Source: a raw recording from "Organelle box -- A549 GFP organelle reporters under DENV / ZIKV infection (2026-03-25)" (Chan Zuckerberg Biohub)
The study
Live A549 human lung adenocarcinoma cells, each well carrying one GFP-tagged organelle marker, were imaged in 3D every 6 h on a spinning-disk confocal in two uninfected wells, a dengue-infected well and a Zika-infected well.

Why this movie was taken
It is one field of dengue well C4, part of a systematic collection for comparing organelles and cell shape across conditions; nobody chose it for what it shows. Left: GFP-tagged SLC3A2, a plasma membrane marker, as a maximum projection that may not span the cells' whole depth (gamma 0.7; the brightest parts can saturate). Right: label-free phase, one plane, reconstructed from brightfield. There are only 4 frames, at 0, 6, 12 and 18 h after the first; filming began a few hours after virus was added, exact delay and dose not given. Scale 0.353 µm per pixel (fluorescence is reduced in size). No channel reports which cells are infected. Cells can move, divide or detach unseen between frames. Bleaching, drift and focus are not corrected. Fields of one well may overlap and are not independent replicates.

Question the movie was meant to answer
Over 18 h in a dengue-exposed well, do the distribution or brightness of SLC3A2-GFP, or the cells' shape, number and arrangement, change, and if so how?

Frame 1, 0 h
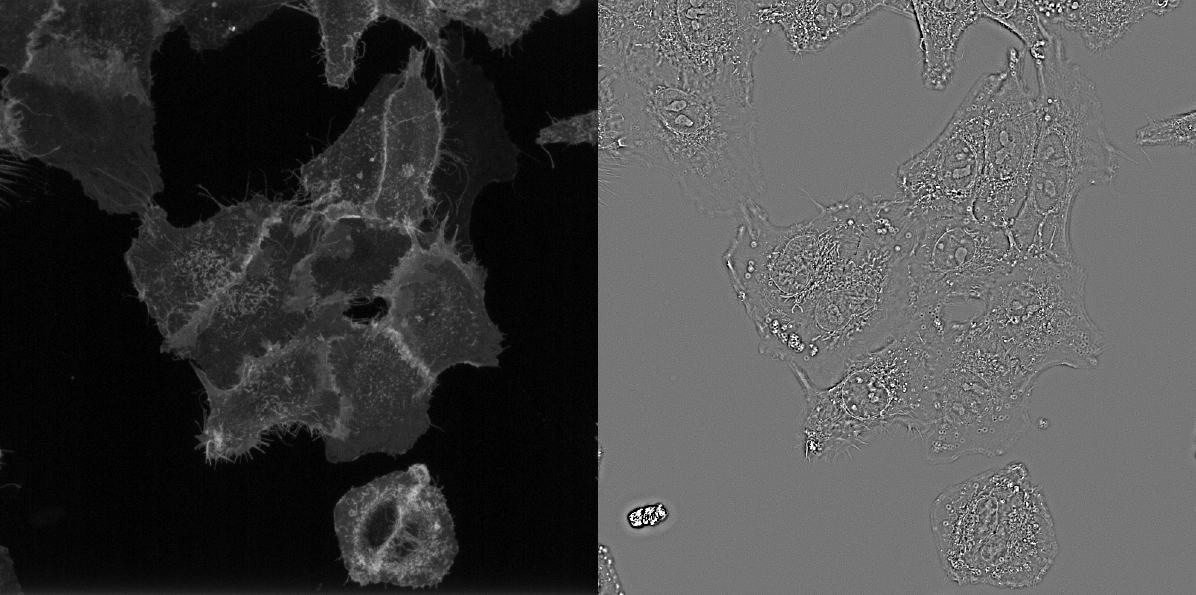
These A549 cells are a spreading lung epithelial line, and tagged SLC3A2 (CD98 heavy chain) outlines their plasma membrane. From other work, SLC3A2 escorts amino-acid transporters such as LAT1 to the surface [PMC10562705] and binds β-integrins [PMC3386947], linking nutrient uptake to adhesion. Dengue virus enters by endocytosis and replicates on ER membranes, so any effect on this marker would probably be indirect, through altered protein synthesis, trafficking, adhesion or survival. The experiment asks whether surface SLC3A2 or the cells' organisation changes over 18 h.

At this first time point the cells look attached and well spread, covering a little under half the field. They form a cohesive island with a small gap between neighbours. Narrow contacts and tethers already join this island to the groups around it, ringing a bare space of about 4,000 µm²; its other edges face open substrate. A separate compact pair, with two nuclei, lies below. SLC3A2 is brightest along many cell contacts, where two membranes lie together or overlap and add up in projection. It also fills thin filopodia or retraction fibres at free edges, and short, worm-like structures over some cell bodies that are probably dorsal microvilli. Signal differs between neighbours, perhaps through unequal expression or partial depth coverage. Phase shows intact nuclei with nucleoli and granular, vesicle-containing cytoplasm. Nothing here identifies infected cells, and because virus was already present, this is not an uninfected baseline.

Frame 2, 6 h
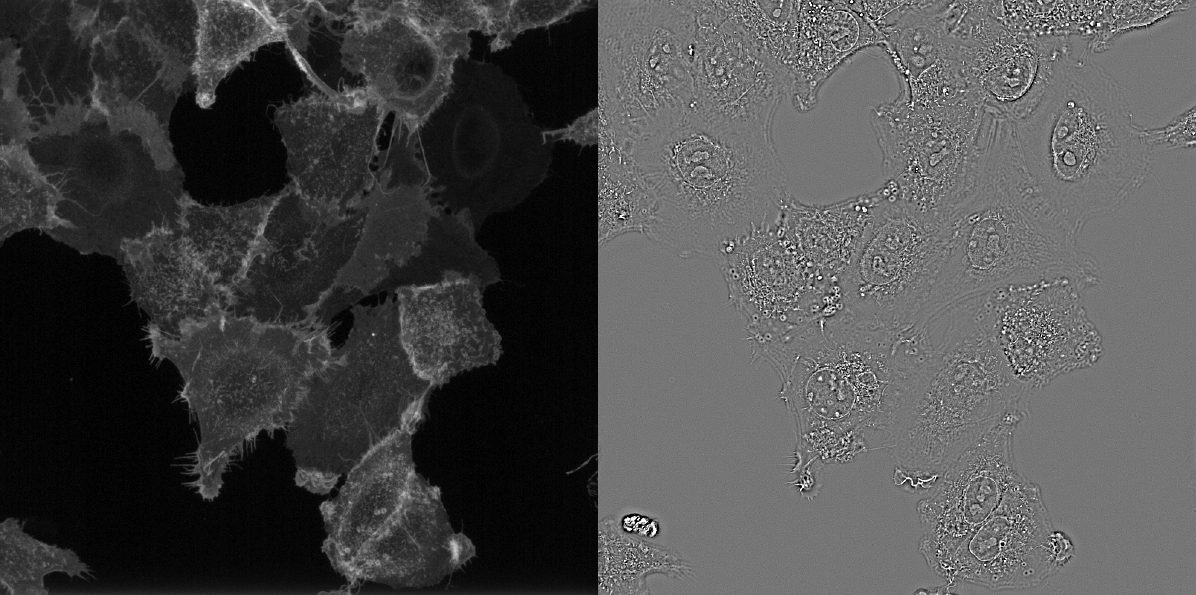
The A549 cells have stayed attached and motile, remodelling their sheet rather than falling apart. They have advanced into the bare space that was already ringed at 0 h, shrinking it from about 4,000 to 1,600 µm², while the narrow contacts around it have broadened and the island has joined the lower pair. The island's small internal gap has not sealed but has been reshaped into openings along the same junctions, and slits have appeared between upper cells, so contacts are being both made and lost. Taut SLC3A2-lined strands between those upper cells are probably retraction fibres or tethers left as membranes pulled apart.

SLC3A2 remains at the surface, along contacts, edges and microvillus-like projections, with no obvious shift inward. A cell at the right free edge, probably the one there at 0 h, has shrunk in area by about a quarter and become densely textured and granular. Its marker is about a quarter brighter per area but nearly unchanged in total, which supports folded membrane packing more marker into each projected area rather than new expression. The lower pair shows the converse, spreading and dimming. One broad neighbour is exceptionally dim, about a quarter of the average cell signal at both times, so low expression is more likely there. Ordinary migration explains the sheet's changes; nothing points specifically to dengue.

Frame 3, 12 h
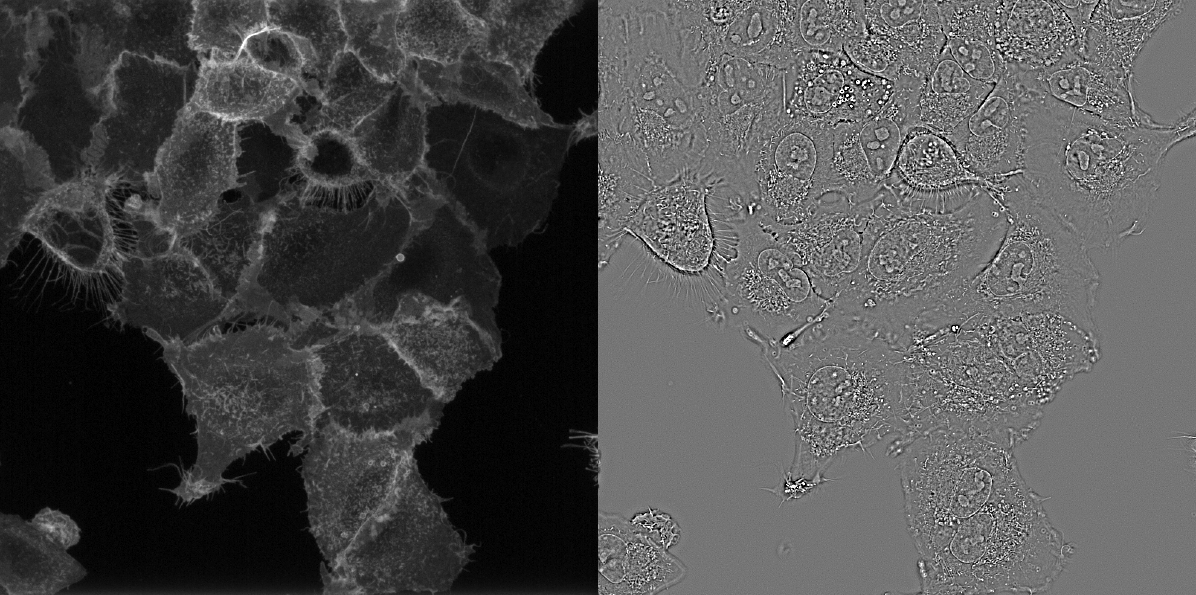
The A549 cells have closed almost all of the ringed bare space, and cell cover has risen from about 57 to 68% of the field. Cells now occupy the space, their SLC3A2-lined borders meeting or overlapping, with only small openings left. More nuclei crowd the upper sheet, but with 6 h between frames, migration into the field and division cannot be separated.

Against this spreading, two cells have pulled in their margins: one at the left free edge, one inside the sheet. Each is ringed by dense, radial SLC3A2-positive fibres, probably retraction fibres still anchored where the cell had spread, and phase shows sharp, thick borders. Their dark centres probably mean that the raised upper membrane lies outside the projected depth, rather than that SLC3A2 was lost. Neither shows a clear nuclear outline or clear chromosomes, so mitotic rounding, ordinary retraction and early detachment all remain possible. Uninfected wells contain rounded cells with the same fibres and dark centres, one of them in anaphase, so this form needs no virus.

Near the inner cell, a compact, SLC3A2-bright cell has filled with round refractile bodies, perhaps lipid droplets or swollen vesicles; similarly loaded cells occur in an uninfected well. Elsewhere SLC3A2 stays on contacts and microvillus-like projections, without clear internalisation.

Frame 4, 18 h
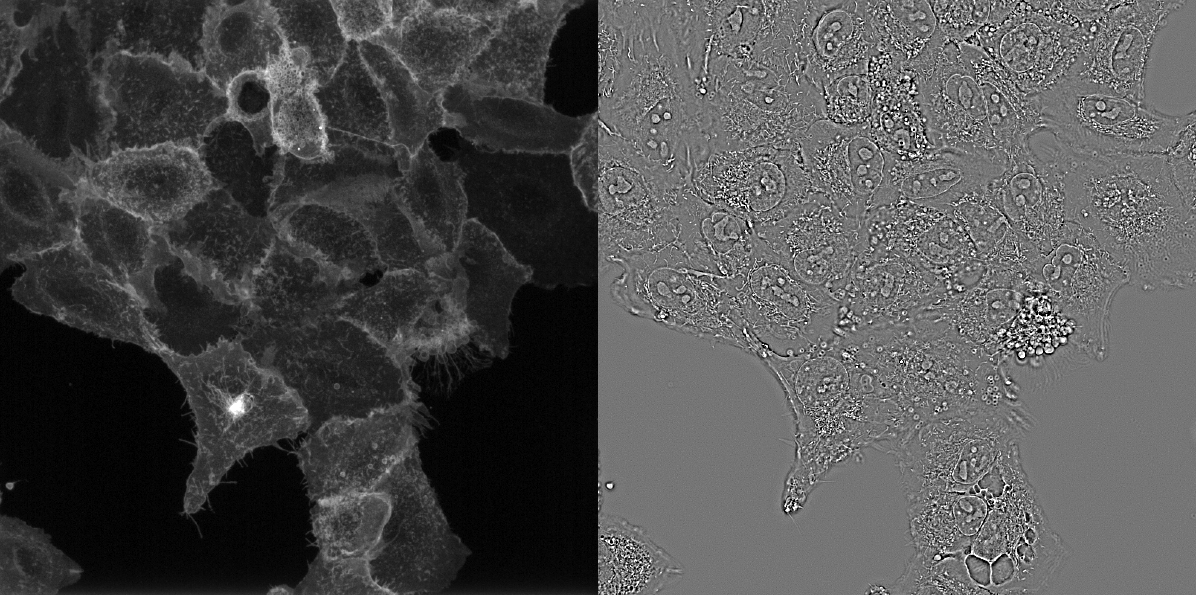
The A549 sheet becomes more crowded and continuous while covering hardly more ground (about 68 to 70% of the field), but a few cells now look stressed. Spread, nucleated cells occupy the sites of both contracted cells seen at 12 h. Respreading, division or replacement by neighbours could explain this, so contraction there cannot be read as the start of death.

By contrast, where the contracted, granular cell sat at the right free edge, a cell has become a cluster of round, SLC3A2-lined blebs above retraction fibres. It is probably dying, by apoptosis or a lytic route. In the upper sheet a compact cell or pair is crammed with round bodies, its bright SLC3A2 drawn into a fine mesh, beside a rounded cell with a dark centre. Large clear compartments have appeared in the lower cells, where a third, compact nucleated cell now lies. The wall between the two largest carries no SLC3A2 rim, which leans toward swollen internal vacuoles over fluid pockets between cells, though the projection may miss such membrane. Zika-induced, ER-derived vacuolisation is known from other work [PMC6971992], but stress unrelated to infection could also do this.

In one edge cell, SLC3A2 has gathered into an intense patch beside the nucleus with radiating strands: bundled microvilli, folded membrane or an internal recycling compartment, which the projection cannot distinguish. Most cells retain surface SLC3A2 without widespread loss or internalisation. These isolated changes are compatible with dengue but do not establish it.

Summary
A549 cells form a migratory epithelial sheet, and SLC3A2 at their surface is known from other work to link amino-acid transport with integrin adhesion. At 0 h, the cells form a cohesive island loosely tethered to its neighbours around a bare space of about 4,000 µm², with the marker along contacts, filopodia or retraction fibres, and probable microvilli. By 6 h, that space has shrunk to about 1,600 µm², the island has joined the lower pair, and contacts have been both made and lost. By 12 h, cells have closed almost all of the space and more nuclei crowd the upper sheet, through migration, division or both. Two cells have contracted onto fringes of SLC3A2-positive fibres, but spread cells occupy their sites at 18 h. The sheet is then more continuous, although a right-edge cell that had contracted and turned granular by 6 h has probably died as a cluster of blebs, clear compartments have appeared among the lower cells, and another cell carries an intense SLC3A2 patch. Throughout, remodelling and spreading dominate, while most cells keep the marker at their surface.

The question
The movie answers the descriptive question partly and cannot attribute any change to dengue. The cells' arrangement clearly changes: cover rises from about 45 to 57, 68 and 70% of the field, the bare space fills, and recognisable nuclei roughly double by eye, from division, immigration or both. Shape changes include contraction at the right edge by 6 h and elsewhere at 12 h, and blebbing at 18 h. SLC3A2 stays mainly on surfaces and contacts; the 18 h patch is a single-cell exception. Mean signal over cells rises by about 15%, but rises of about 7 to 15% occur in three uninfected fields, where cover also grows and cells round up in the same way. These changes therefore look like ordinary crowding and growth, within the limits of bleaching, focus and partial depth. In other work, A549 cells all infected with dengue looked like mock-infected cells at 28 h [PMC3966871], so the lack of a sheet-wide change does not show that cells were uninfected. Four frames without an infection marker, and few fields per well, cannot exclude a small effect.

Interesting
1. One edge cell concentrates SLC3A2 beside its nucleus at 18 h, with radiating strands. This could be a recycling or Golgi-associated pool, or folded surface membrane. The patch is clear, its location uncertain. Surface-only antibody labelling, Rab11 and Golgi markers, and full-depth stacks would distinguish these; viral antigen staining would test a link to infection.

2. Large, thin-walled clear compartments appear among the lower cells between 12 and 18 h. The wall between the two largest carries no SLC3A2 rim, which slightly favours internal vacuoles over fluid trapped between cells. Similar compartments occur in a Zika field, and a possible one in another dengue field, at 18 h; none was evident in the three uninfected fields examined, too few to call it viral. Membrane-impermeant dextran, ER and LAMP1 markers, viral antigen staining, faster imaging and more controls would help.

3. Two sources of brightness differences separate here. One broad upper-right cell, probably the same throughout, carries roughly a quarter of the average signal at all four times, suggesting stable low tag expression. The right-edge cell brightened per area as it contracted and the lower pair dimmed as it spread, suggesting membrane packing. I am confident of the persistence, less of the causes. A membrane dye for ratio imaging, SLC3A2 antibody and lineage tracking would test them, and amino-acid uptake assays would show whether they matter.

